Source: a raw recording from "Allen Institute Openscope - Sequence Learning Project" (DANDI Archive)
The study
Head-fixed mice on a running wheel passively watch three 2 s natural movie clips (A, B, C) while four visual cortical areas are imaged at two depths each. Random-order sessions come before and after training with the fixed sequence A-B-C. The collection was made to ask whether cortical neurons come to predict a learned sequence, and whether this is common to several areas.

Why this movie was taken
It is one excerpt of many, not chosen for its content. Awake male mouse 690567 (145 days, Cux2-CreERT2;Camk2a-tTA;Ai93) had 2 earlier training sessions on record. Two-photon imaging of primary visual cortex, 157 µm deep, 26 min into the session (repeats 260-270 of 500). GCaMP6f in upper-layer excitatory neurons brightens when a cell fires. Left: fluorescence, fixed contrast. Right: same field as dF/F against each pixel's median in this clip, 0% (black) to +26% (white), smoothed more; increases only. Flickering speckle is noise. 142 frames, about 0.42 s apart, each averaging 4 raw frames, so faster changes are blurred. Pixels 1.21 µm. Motion-corrected by the authors; bleaching uncorrected. Clips run back to back: A starts at 0.8 s and every 6 s after, B at 2.8 s, C at 4.8 s. Recorded running speed is 0 cm/s throughout.

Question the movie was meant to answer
Which cells, if any, change in fluorescence during the repeated sequence, when, and with any relation to the clips?

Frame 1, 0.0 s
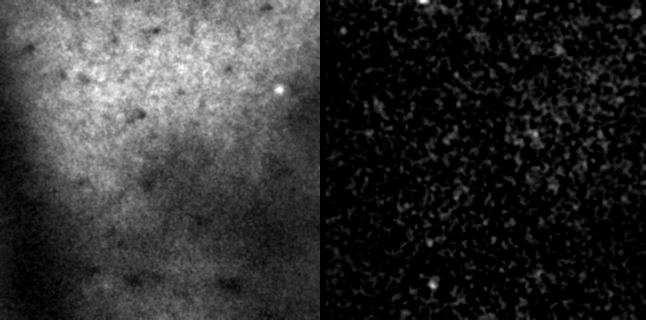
This is layer 2/3 of primary visual cortex in an awake, stationary mouse. Its Cux2-lineage excitatory neurons receive visual input relayed from thalamus through layer 4, along with local recurrent and feedback input, while inhibition keeps firing sparse. Spikes open calcium channels, and calcium binding brightens GCaMP6f within a fraction of a second; the signal then decays over roughly a second, so it trails the spiking. With A-B-C repeating hundreds of times, the test is whether particular cells fire at a consistent point in the cycle, through visual tuning, adaptation or learned expectation.

Most of the population is quiet now, late in clip C. The tissue glows diffusely, mainly from neuropil, the mesh of labelled dendrites and axons, and few somata stand out, as expected for cells with low resting calcium. Small dark gaps are probably capillaries or unlabelled cell bodies, and the broad dim regions are probably shadows of overlying surface vessels. Two compact sites exceed their own baseline, one at the field's edge and one roughly soma-sized in the dimmer tissue opposite; both are candidate active neurons, though one frame cannot link them to C. The brightest compact body shows no increase, so it is probably a steadily bright cell or debris rather than one firing now.

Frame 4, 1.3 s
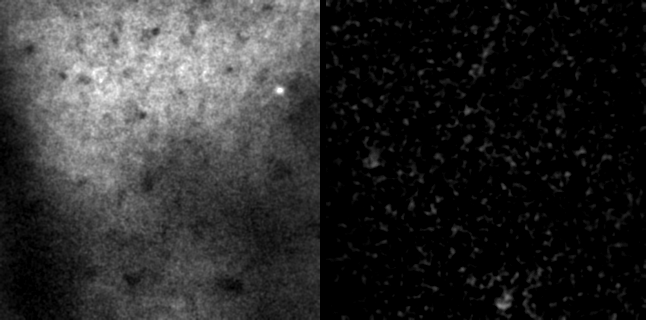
Activity stays sparse and moves from one small site to another as clip C gives way to A; no group of cells switches on together. The soma-sized site in the dimmer tissue is still about 20% above its baseline at 0.4 s and is gone by 0.8 s, which fits a small calcium transient in a neuron that fired late in C. The site at the field edge is strong in only one sample. The tissue stays in place to within half a micrometre, so sideways motion is an unlikely cause and a neuron cut off by the edge remains possible.

Around A's onset at 0.8 s, two other sites brighten by 12 to 20%, one in the bright neuropil and one in the dimmer tissue, and both fade by 1.3 s. Such short signals probably reflect a few spikes. They rise so close to the clip change that they could belong to the end of C as easily as to A, because visual input takes about 0.1 s to reach cortex and each sample spans 0.4 s. By 1.3 s a different site near the field's lower margin is brightest, with a fainter patch elsewhere in the dim tissue. These could be responses to A or spontaneous firing; only recurrence at later A onsets can tell.

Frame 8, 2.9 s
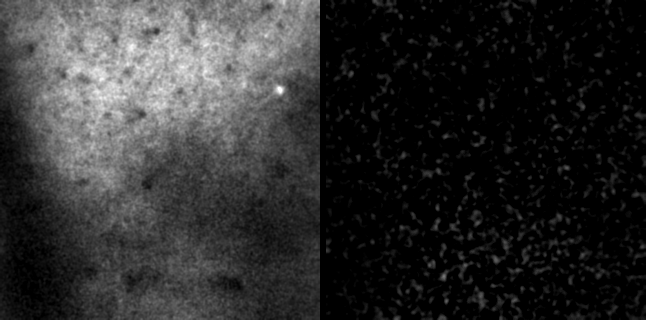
Activity peaks briefly in the middle of clip A and then lapses, still with no coordinated group of cells responding. At 1.7 s the brightest site is at the lower margin, near but distinct from the one at 1.3 s, which has faded. It rises about 24% above its surroundings and also brightens in the fluorescence itself, so a neuron cut by the field edge is probably firing; the tissue does not shift enough to mimic this. A smaller spot in the dimmer tissue brightens too, perhaps a process or part of a soma, and a loose patch appears in the bright neuropil. Most of this is gone by 2.1 s, so any transients were small.

The diffuse signal does not rise as A continues. At 2.1 s it falls by about 2% in the dimmer tissue and holds steady in the brighter tissue. By 2.9 s the pattern has reversed, up nearly 3% in the dimmer tissue while the brightest falls slightly. Regional changes in neuropil input could do this, though the light itself does not identify its source. B began only at 2.8 s, too recently for the quiet of the cells at 2.9 s to rule out a response.

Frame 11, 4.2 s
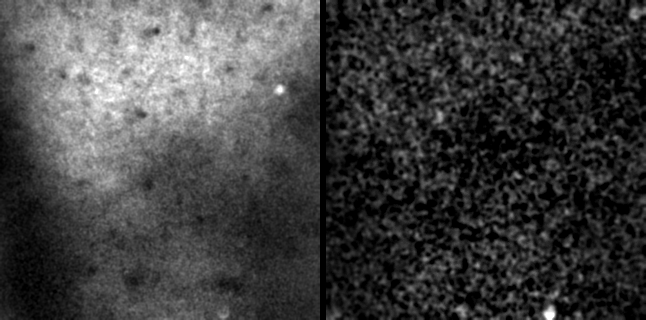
During clip B one neuron gives the clearest somatic signal so far. By 4.2 s, 1.4 s after B began, a soma at the lower margin brightens about 32% above its surroundings and appears in the fluorescence itself as a small ring, the pattern expected when GCaMP6f fills the cytoplasm but is excluded from the nucleus. It was not evident at 3.8 s, so it probably fired a burst within the last half second. A second site near the field's side edge is raised by 15 to 19% at 3.4 and 3.8 s, then fades, fitting a smaller transient soon after B's onset. A compact spot in the upper tissue rises about 15% at 3.8 s but lasts one sample and is weaker evidence.

Weak signal also rises across the whole field from the low at 2.9 s, by about 6% in bright and dim tissue alike. The dark gaps keep their contrast as it rises, so a depth shift has no support here and does not explain the ringed cell. Neuropil input driven by B is the likelier reading, although a change in excitation could also scale all the tissue together. Recurrence in later B clips would test the tuning.

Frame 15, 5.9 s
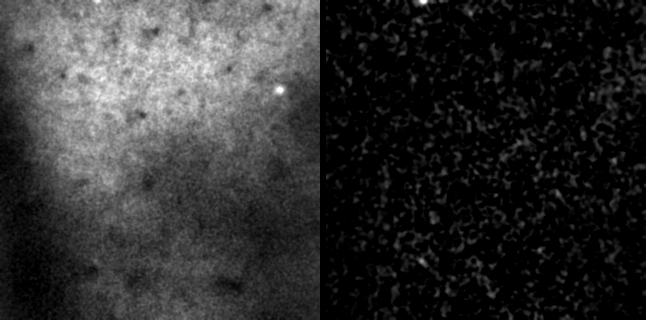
The ringed neuron's signal collapses as B ends, and early C brings only brief, separate brightenings rather than a shared response. By 4.6 s the ring has vanished from both the fluorescence and dF/F, even when compared with the tissue around it. That is quick for a strong GCaMP6f transient, but the tissue holds its position and the dark gaps stay sharp, so the ring was probably a real, short burst rather than a cell moved into view. The field as a whole drops by 6 to 7% at the same moment. The drop comes before C starts at 4.8 s, so C did not cause it, and a fall in neuropil drive or in excitation remains possible.

At 5.5 s, 0.7 s into C, a small spot brightens at the lower border of the bright neuropil. It lies well inside the field and shows in the fluorescence too, so a dendritic segment or part of a soma probably fired briefly; it is gone by 5.9 s. A stronger site then appears at the upper margin, 1.1 s into C, about 28% above its surroundings. It is the same site that was raised at 0.0 s, 1.2 s into the previous C. Two matching appearances suggest a cut-off neuron that responds midway through C, though two cycles are too few to prove it.

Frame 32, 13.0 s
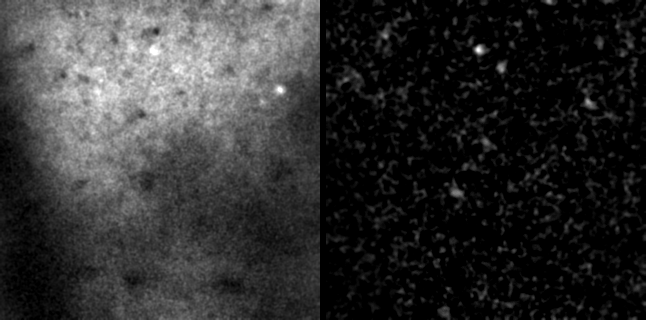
The population still fires sparsely, but several sites now return at the phase where they were active one cycle before. At 6.7 s, as C ends, a compact body in the bright neuropil rises about 17%; it is the site raised at 0.8 s, at the previous hand-over from C to A. In B the side-edge site comes back weakly at 9.3 to 9.7 s, and the ringed cell's position rises about 10% by 10.1 s, repeating their earlier order. At 12.2 s, 1.4 s into C, the soma-sized site in the dimmer tissue rises 27%, as it did late in C at 0.0 to 0.4 s. Such returns are what visual drive by particular moments in the clips would produce.

Other events are new. A rounded neuron near the upper margin brightens 26% at 8.0 s, 1.2 s into A, and is still raised at 8.4 s, when two compact neighbours join it. At 11.8 s, 1 s into C, a soma near an upper corner brightens about 30%, probably a neuron firing. By 13.0 s it has faded, and four or five separate sites are raised, the strongest a compact body in the bright neuropil. A began only 0.2 s earlier, so these cells may reflect late C, A's onset or anticipation of it.

Diffuse signal is high in mid-B, dips late in B and rises again in C. The first cycle had the same shape, so this now looks clip-locked, as B- and C-driven neuropil input would be.

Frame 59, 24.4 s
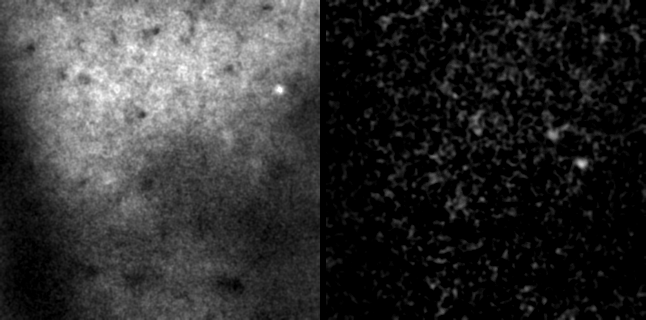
The active cells now follow clip order more clearly, and B drives the strongest joint activity so far. At 15.6 s, 0.8 s into B, the side-edge neuron brightens 58% above its surroundings and shows as a whole ringed soma. The ringed cell at the lower margin returns in the same sample, with two bodies across the field and the upper-corner neuron, so widely spaced cells share this drive. The side-edge signal falls to 41% and then 13% over the next 0.8 s, the gradual decay expected of GCaMP6f. It rises again by 30% at 21.5 s, its fourth B in a row if the faint rise at 9.7 s counts. The ringed cell is absent at 21.9 and 22.3 s, so its response to B is less reliable.

In A, at 20.2 s, the upper-margin neuron of 8.0 s brightens again at nearly the same phase, and a separate site at that margin follows by 20.6 s. The body raised at 13.0 s stays bright through 13.9 s, then is quiet. Two bodies in the dim tissue flash strongly near A's limits, one at 14.7 s as A ends and one at 18.9 s as it starts. In C the upper-corner neuron rises 30% at 17.7 s, matching 11.8 s. Late C differs between cycles, with two sites toward the side edge at 18.5 s and two neighbours at the border of the dimmer tissue at 24.4 s.

The whole-field drop from 22.3 to 22.7 s resembles earlier drops late in B. Its recurrence favours a clip-related change over chance depth movement.

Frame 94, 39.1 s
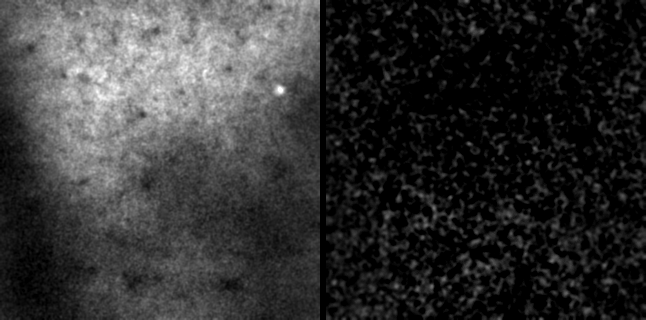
Individual cells keep returning at their own phases, so this sparse activity is organised by the clips. In A the upper-margin neuron fires a third time at 26.1 s, 1.3 s in. At 31.6 and again at 37.4 s, 0.6 to 0.8 s into A, a body in the upper bright neuropil and one at the side edge brighten together by 20 to 29%. They lie about 300 µm apart, so a shared input carried by A is more likely than a local event. The body in the bright neuropil that marks the change from C to A returns at 24.8 and 30.7 s.

In B the side-edge neuron rises 41% at 27.8 s with the two bodies across the field, and the ringed cell and the upper-corner neuron follow at 28.2 s, each by about 32%. The ring is clear again at the same place, which strengthens its tuning to B. In the next B the side-edge neuron is weaker, about 15% at 33.7 s, and the ringed cell's position rises only about 12% at 34.1 s, so both vary in strength between repeats.

At 38.3 s, 1.5 s into A, another soma in the upper bright neuropil rises about 29% for one sample. It lies well over 100 µm from the upper-margin neuron, so it is a different cell, and having fired clearly only once it may be spontaneous or rarely driven. The tissue shows no displacement then, so a burst is the likelier cause. At 39.1 s, 0.3 s into B, no cell stands out.

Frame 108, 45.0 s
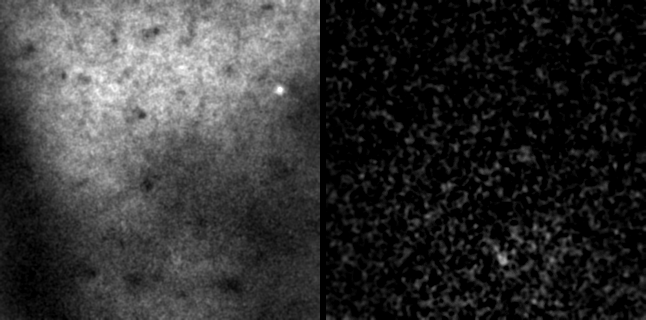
The diffuse signal again follows B, but the side-edge neuron misses this repeat, so individual cells are less reliable than the tissue around them. The whole field rises between 39.1 and 40.0 s and is low again 0.2 s into the next B. In absolute terms the brightest tissue gains about three times as much light as the dimmest, and in proportion it gains slightly more. Stray screen light would add more evenly, so indicator in the tissue is the better source, and B-driven neuropil input is likely. The side-edge neuron stays at baseline, while the ringed cell's position rises about 16% at 40.4 s, without a clear ring.

In C the upper-corner neuron brightens 52% at 41.6 s, its strongest signal so far, and the upper-margin site seen midway through C at 0.0 and 5.9 s returns with it. At 42.9 s, 0.1 s into A, a body in the bright neuropil brightens about 17%. It is the one seen at 0.8, 6.7, 24.8 and 30.7 s, always where C meets A; the body at 13.0 s was another cell, about 80 µm away. Firing this early probably began at the end of C. It could be a response to C's last images or anticipation of A, and the fixed order cannot separate them. The body is back to baseline by 44.2 s, in late A, when two sites in the dimmer tissue are raised; another appears lower there at 45.0 s.

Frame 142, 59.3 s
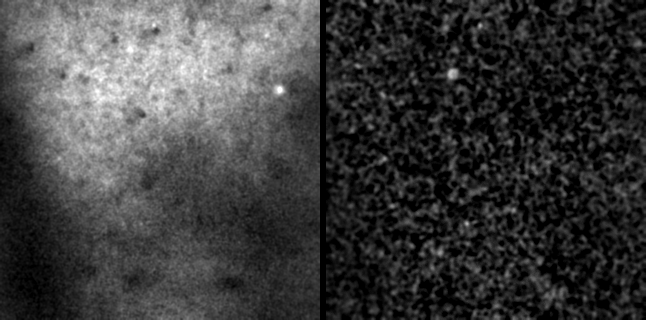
Cells tuned to A and then to B fire in turn, completing the pattern of earlier cycles. At 55.5 s, 0.7 s into A, three widely separated bodies brighten by 30 to 42%: one in the upper bright neuropil, one at the side edge and one at the lower margin. The first two are the pair that fired together at 31.6 and 37.4 s, so shared drive from A is the likely cause; the third joins clearly only here. The pair is still raised by about 15% at 56.0 s and gone by 56.4 s, a decay that fits calcium transients better than a shift in depth. The upper-margin neuron fires late in A at 50.1 s, and more weakly at 56.4 s. As A ends at 56.8 s, a body in the dim tissue rises 44%, where one rose at the same phase at 14.7 s.

In B the side-edge neuron responds at 45.9, 51.7 and 57.6 s, by 16, 31 and 54%, and the ringed cell returns at 52.2 and, weaker, at 58.1 s. Other bodies join at 57.6 and 58.1 s as diffuse signal peaks. Gain therefore varies widely while timing holds.

The tissue is also raised 0.5 s into C at 59.3 s, as in earlier cycles, so the diffuse signal follows C as well as B. A rounded, soma-sized body now rises about 16%, probably a neuron firing. It lies beside, not on, the body seen at 55.5 s, and its site also rose early in C at 23.1 and 35.3 s.

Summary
Upper-layer excitatory neurons in this awake, stationary mouse receive visual input through layer 4 along with local and feedback signals, while inhibition keeps firing sparse. Spikes admit calcium, which brightens GCaMP6f and trails firing by a fraction of a second. Few cells were bright at once, but many returned at a fixed phase of the sequence.

In B, a soma near the side edge brightened at about 3.4, 9.7 (faintly), 15.6, 21.5, 27.8, 33.7, 45.9, 51.7 and 57.6 s, nine of ten repeats, by up to 58%. A ringed cell at the lower margin was clearest at 4.2, 15.6, 28.2 and 52.2 s. In A, an upper-margin neuron fired 1.2 to 1.6 s in on five of ten repeats, and a distant pair fired together at 31.6, 37.4 and 55.5 s. Another body fired where C meets A in six cycles, and an upper-corner neuron fired in late B or C. Diffuse signal rose about 3% on average in mid-B, dipped as B ended and rose again in C.

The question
Largely answered for this field: at least five sites repeat their timing across cycles more than shuffled timing allows. The tissue moved less than half a micrometre and kept its focus at the main events, so movement is an unlikely cause. Fixed order alone cannot separate a response to the images from learned expectation. A random-order recording of the same field four days earlier, made after 500 A-B-C repeats, helps. There the site of the upper-margin neuron rose in all nine A clips and not appreciably in B, C or grey, and the ringed cell's site favoured B, whichever clip came before. Clip content can therefore drive these cells without the learned order, though order may still change their strength. One area and depth cannot show whether several areas share this.

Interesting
First, the side-edge neuron keeps its time but not its strength: 58% at 15.6 s, 9% at 9.7 s, absent near 39.5 s. The mouse never ran, so arousal, gaze or adaptation could set the gain. In other mice, V1 neurons answer repeated natural movies with brief episodes that are stable in time but unstable in gain over weeks (PMC8397750). In the earlier random-order recording this site rose strongly in only one of ten B clips. I am fairly sure of the variation, not the cause. Pupil and eye tracking would test it.

Second, its signal begins 0.5 to 1 s after B's onset, beyond the usual visual delay of about 0.1 s. It probably responds to a feature midway through B rather than to the clip change. Confidence is moderate. Presenting B cut into segments would test it.

Third, the body that fires where C meets A looks like a candidate for predicting A. In the random-order recording its site rose as C ended on most repeats, even when B or another C followed. It is therefore probably driven by C's last images. Confidence is moderate, since that recording also followed A-B-C exposure. Omitting A after C, or ending C early, would decide.

